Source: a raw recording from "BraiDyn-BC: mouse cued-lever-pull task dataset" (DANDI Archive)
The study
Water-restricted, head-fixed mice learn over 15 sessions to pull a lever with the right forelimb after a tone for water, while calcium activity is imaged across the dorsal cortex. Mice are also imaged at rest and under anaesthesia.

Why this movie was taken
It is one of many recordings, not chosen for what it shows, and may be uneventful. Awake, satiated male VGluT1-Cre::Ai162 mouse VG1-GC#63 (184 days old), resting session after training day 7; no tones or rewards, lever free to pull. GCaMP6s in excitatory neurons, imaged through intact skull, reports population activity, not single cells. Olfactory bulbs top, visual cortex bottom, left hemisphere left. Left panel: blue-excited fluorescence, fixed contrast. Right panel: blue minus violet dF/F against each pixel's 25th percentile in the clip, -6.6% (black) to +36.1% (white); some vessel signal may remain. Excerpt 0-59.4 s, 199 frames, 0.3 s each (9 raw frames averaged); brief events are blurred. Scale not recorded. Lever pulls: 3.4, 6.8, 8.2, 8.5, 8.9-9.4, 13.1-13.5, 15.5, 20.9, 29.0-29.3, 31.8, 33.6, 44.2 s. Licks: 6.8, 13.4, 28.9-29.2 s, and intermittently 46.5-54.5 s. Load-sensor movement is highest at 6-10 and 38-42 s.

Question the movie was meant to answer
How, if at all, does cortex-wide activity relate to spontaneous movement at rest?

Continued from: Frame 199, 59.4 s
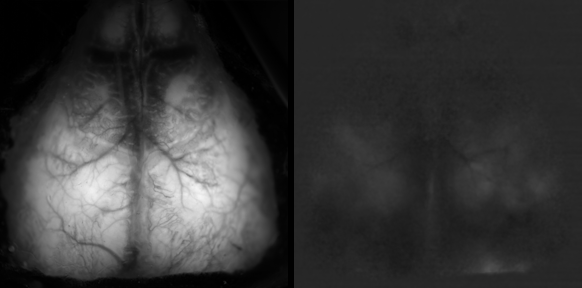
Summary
Excitatory neurons across the dorsal cortex alternated between quiet phases and largely bilateral episodes lasting about 1-6 s. GCaMP6s reported their summed calcium; shared thalamic, callosal and neuromodulatory drive probably coordinates them. Two networks recurred. A frontal motor and lateral, probably whisker and orofacial, network was active around pulls at 3.6, 13.2, 15.6, 20.7 and 44.1 s. At 21.0, 31.8 and 33.9 s posterolateral visual cortex joined and overtook it on the right, making nearly the whole cortex active; these bursts collapsed within about 0.6 s. Limb and trunk somatosensory cortex instead dominated during strong body movement, at 8.4-9.6 s and 39.6-42.9 s, with the olfactory bulbs bright, and ended steeply by 43.5 s. It also kept rising after the 29.0 s pull, to about 30.0 s. A retrosplenial-led episode at 26.7 s came with no logged pull or lick and almost no body movement. Troughs followed many episodes and often lifted from front to back, ending in a quiet phase at 59.4 s. Reduced firing probably contributes to them, but residual blood signal may too.

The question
The movie answers it partly. Cortex-wide activity often accompanies spontaneous movement, and its pattern differs with the movement. Averaged over the load sensor's two-second bins, body movement correlates strongly with somatosensory (r about 0.8) and bulb (0.7) activity but hardly with frontal activity (0.1), which instead rises around pulls. Licking overlaps a frontal-lateral network at 46.5-50.4 s, but that network starts before the first lick and is low around a single lick at 52.9 s. Frontal activity precedes some pulls by about 0.3-1.7 s (from 2.1, 19.2, 28.5 and 31.2 s). Other mice also show activity predicting self-initiated lever pulls (PMC9671502), but 0.3 s averaging and the absence of whisker or face records leave preparation unproven. The 26.7 s episode shows that logged movement is not required; the one at 55.2 s does not, because it follows a lick and comes with raised load-sensor movement. One minute from one mouse cannot establish causation or reliability. Some GCaMP6 lines show large, brief epileptiform events, mainly other genotypes and typically sparing visual cortex (PMC5604087); the bursts' tie to pulls and strong visual response argue against this but do not exclude it.

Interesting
1. Right posterolateral visual cortex exceeds the left at 21.0, 31.8 and 33.9 s, then nearly matches it. The left is stronger at 7.8 s, so the bias is not fixed. It also appears in many pull bursts of this mouse's resting session eight days earlier, which favours uneven excitability or an optical asymmetry over momentary left-eye input or posture. The recurrence is clear; a neural cause is moderately likely. Test in darkness, with eye tracking and across more mice.

2. Activity and troughs often pass from front to back (14.7-15.3, 32.4-33.3, 55.2-59.1 s), and frontal activity leads posterior activity by roughly one frame across the clip. This could reflect a travelling excitability cycle or sequential recruitment. Confidence in the order is fairly high, in a travelling wave moderate; the 15.6 s onset is nearly simultaneous. Test with phase maps at the full frame rate, separate blue and violet traces, and electrode arrays.

3. The olfactory bulbs brighten with somatosensory cortex during body movement and drop with it at 43.2 s. They dip around several pulls, yet show no overall opposition to frontal cortex, and the left bulb alone falls at 47.1-47.7 s. Sniffing coupled to movement or arousal could link them. Confidence in the pairing is fairly high, in sniffing low: the bulbs outlast somatosensory cortex near 58 s, and motion or blood signal may contribute. Test with respiration recording and nostril occlusion.

